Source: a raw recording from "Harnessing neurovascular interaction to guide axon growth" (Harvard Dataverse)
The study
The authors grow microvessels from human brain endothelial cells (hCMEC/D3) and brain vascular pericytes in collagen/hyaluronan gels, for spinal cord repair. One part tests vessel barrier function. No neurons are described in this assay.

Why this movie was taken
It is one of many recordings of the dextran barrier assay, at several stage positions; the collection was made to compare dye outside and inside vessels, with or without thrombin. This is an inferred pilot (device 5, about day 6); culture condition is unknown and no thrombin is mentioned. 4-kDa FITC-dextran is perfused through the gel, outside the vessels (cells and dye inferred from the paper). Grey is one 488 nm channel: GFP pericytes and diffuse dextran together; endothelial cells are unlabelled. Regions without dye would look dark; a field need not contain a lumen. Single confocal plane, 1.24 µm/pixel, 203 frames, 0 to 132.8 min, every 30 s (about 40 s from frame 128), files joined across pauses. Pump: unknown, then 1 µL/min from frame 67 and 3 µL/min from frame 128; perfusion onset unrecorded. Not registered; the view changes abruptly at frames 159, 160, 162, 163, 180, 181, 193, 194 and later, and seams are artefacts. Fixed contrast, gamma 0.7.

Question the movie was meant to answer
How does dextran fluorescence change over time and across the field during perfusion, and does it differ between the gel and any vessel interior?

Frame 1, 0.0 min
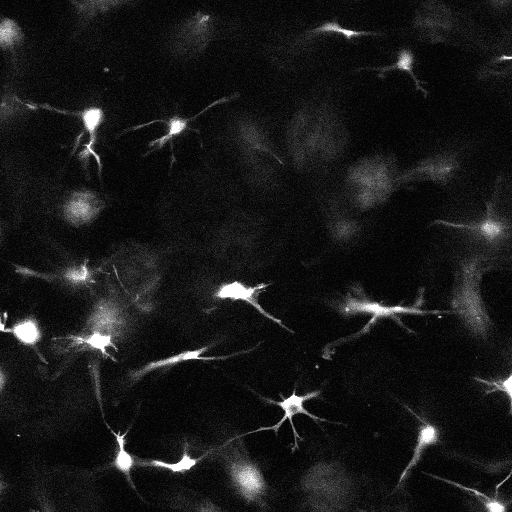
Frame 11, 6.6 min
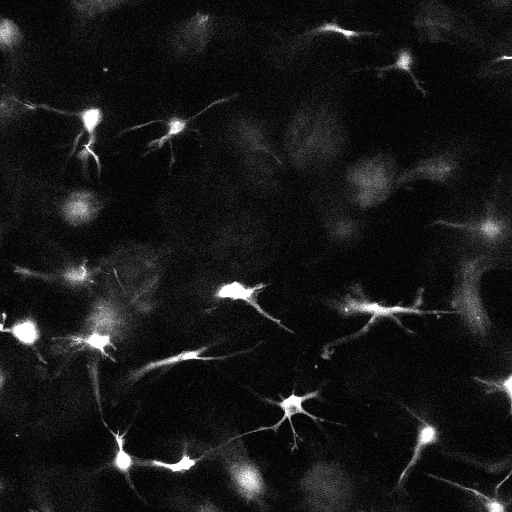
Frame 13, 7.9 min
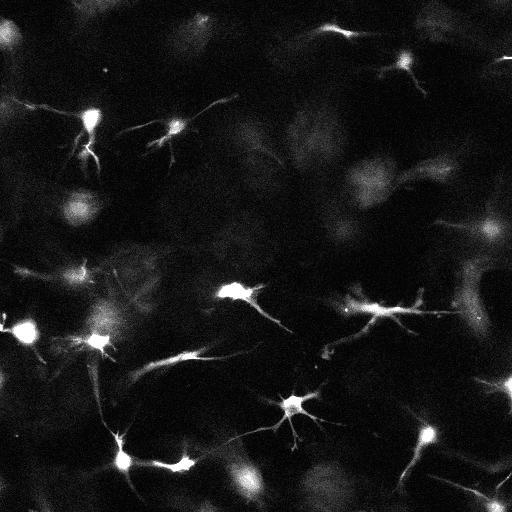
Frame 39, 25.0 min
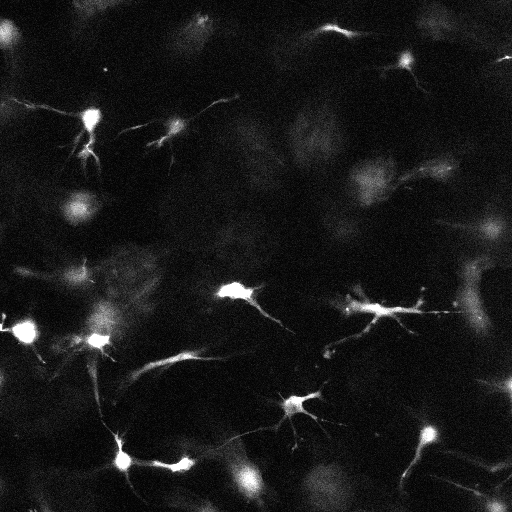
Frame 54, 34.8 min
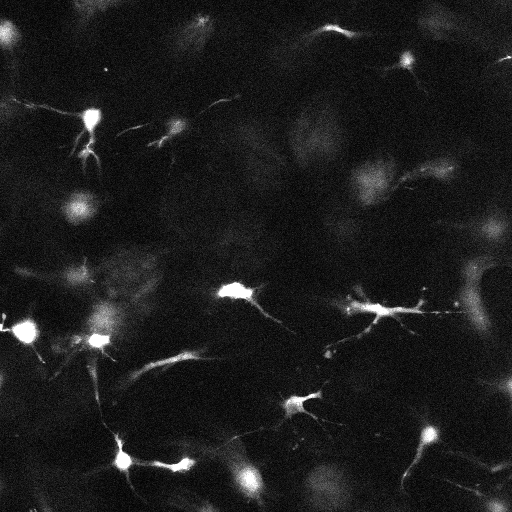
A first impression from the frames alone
A dye-excluding pocket appears where a pericyte's GFP signal disappeared. Seen: the stellate pericyte has a bright body and several arms at 0 min, is a small two-pronged remnant by about 60 min, and is almost gone by 127.5 min. When I carry its starting position forward by the shift shared by the left-edge and bottom oval pericytes, it falls by eye on the centre of a cell-sized dark pocket seen from about 125 to 132.8 min. Inference: the cell may still be there, having lost GFP but still excluding 4-kDa dextran. GFP is several times heavier than this tracer, so a membrane leaky enough to lose GFP should also admit dextran; bleaching or a depth change fits better than lysis. If so, at least one small pocket would be a dimmed pericyte and not, as the notes guessed, an endothelial cell. An unlabelled cell lying just above or below the pericyte is the main alternative.

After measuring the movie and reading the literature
Dark dye-free spot where one pericyte faded
Where one green-labelled pericyte slowly faded from view, a round spot that shut out the perfused dye appeared in its place, but one optical plane cannot tell whether it is the same cell without its label or an unlabelled neighbour at a slightly different depth.

The cause cannot be settled: no z-stack, second label or membrane dye exists in these data. What is seen is one cell. The stellate pericyte is replaced by a dark spot centred about 3 um from its registered starting position. Its local signal falls smoothly to zero near frame 169 and is negative in 25 of 25 registered frames listed from 177 to 203. The spot shows in single raw frames, so averaging and registration did not make it. Its deficit grows in proportion to the dye (r -0.99), as for a volume that excludes dye. Its outline fits the body only loosely (Dice 0.60).

The reader preferred bleaching or a depth change. Neither works well alone. One cell's contrast is its own brightness minus the dye around it, scaled by how much of it lies in the plane. This cell began at the display ceiling and the dye reached about a third of that, so defocus could dim it but not make it darker than the gel. Bleaching fits poorly because a nearby round cell kept its peak to frame 179 while this one fell about twenty-fold.

Two readings remain. I slightly favour a plane sliding through the pericyte into an unlabelled cell or lumen touching it. The arm brightened while the body dimmed, some blurred cells sharpened, and dark pockets are about twice as common 8-30 px from persisting pericytes in this movie. Against it, only 14 of 38 dim bodies brightened, the body widened by just 13% while fading, several cells shrank, and the arm remnant stayed equally narrow. The other reading, at about 30%, is that the cell lost GFP and still partly excludes dye. Even then a 31% deep spot would not prove an intact membrane.

With a fading rule blind to the outcome, 4 of 18 GFP sites in three movies end in the darkest 5% of positions, and 14 do not. The sites as a set are darker than GFP-free positions (p 0.0004; 0.0016 without this cell), but that comparison is not matched for closeness to pericytes, so both readings predict it. Shifting the main-movie sites together gives only p 0.047.

The source paper uses dye exclusion from lumens as its readout; the passages read do not discuss fading pericytes. Shadow imaging, PMC10570379, already reads dye-negative tissue as intact and dye-positive as lysed. What is left is a caution: in one colour and one plane, a dark pocket like this cannot be assigned to a cell type or a lumen.

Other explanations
1. The same pericyte lost GFP but still partly excludes dextran; about 33%. For: 3 um coincidence; points (d)-(g); contrast linear with dye. In 18 faded sites the mean darkness rank is 0.279 (p 0.0004 against GFP-free positions), and 0.295 (p 0.0016) without this cell. But that null is not matched for closeness to pericytes, so a touching neighbour predicts it too. Moving the main-movie sites as a group gives only p 0.047 (5 sites). Against: arm brightens as body dims; 14 of 18 sites are not clearly dark (leftover GFP may hide some). A 31% deep pocket does not show an intact membrane; a dye-filled, solid-rich cell plus blur could give it (inference).
2. Depth change alone of the same GFP-filled cell; about 3%. In one blurred channel contrast is about f x (G - D). G began at the display ceiling and D was 0.17 at reversal and 0.35 at the end, so defocus shrinks contrast but cannot reverse it.
3. Bleaching alone; about 5%. The round cell kept its 0.87 peak to frame 179 and the bottom blob rose while this cell fell 0.99 to 0.05. But saturation hides loss in bright cells, and many other cells did dim.
4. Chance alignment with an unrelated pocket; about 9%. Single-site chance 0.3-0.7%, on a site picked by eye.
5. Registration or seam artefact; about 2% (raw single frames show it).

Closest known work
Nearest: PMC10570379 (opened, passages): confocal shadow imaging with EGFP microglia; after a laser lesion, dye-negative structures are read as intact or blebbing, dye-positive as lysed. Same: dye exclusion as a membrane-integrity readout beside GFP cells. Differs: separate colours, brain slices, no labelled cell turning into a shadow. 
PMC8341626 (opened, passages): cells as dark objects in dextran-filled tissue, compared with GFP and photobleaching. Differs: two colours, intravital, no fading-cell test. 
PMC9205398 (opened, passage): laser ablation of single pericytes, loss of reporter fluorescence in soma and processes. Differs: in vivo, dextran in the vessel lumen. 
PMC4512698 (abstract opening in search only): pericyte-covered 3D microvessels. 
Left as new: one single-colour, single-plane case of a bright pericyte position turning dark, with its cause unresolved.

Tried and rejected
Registration artefact. Uniform bleaching. Pure defocus of the same bright cell (sign argument, a check numbers). A general rule that faded sites leave pockets: 2 of 11 hand-picked bodies (mean rank 0.305, p 0.011), 4 of 18 with the blind rule. Uniform focus shift: only 14 of 38 dim bodies brighten. Jump frames as a small z-stack: other views or seams, no stellate body at another depth. Outline match: Dice 0.60. Searches for GFP loss with retained tracer exclusion found no match; few, and limited to open titles and abstracts.

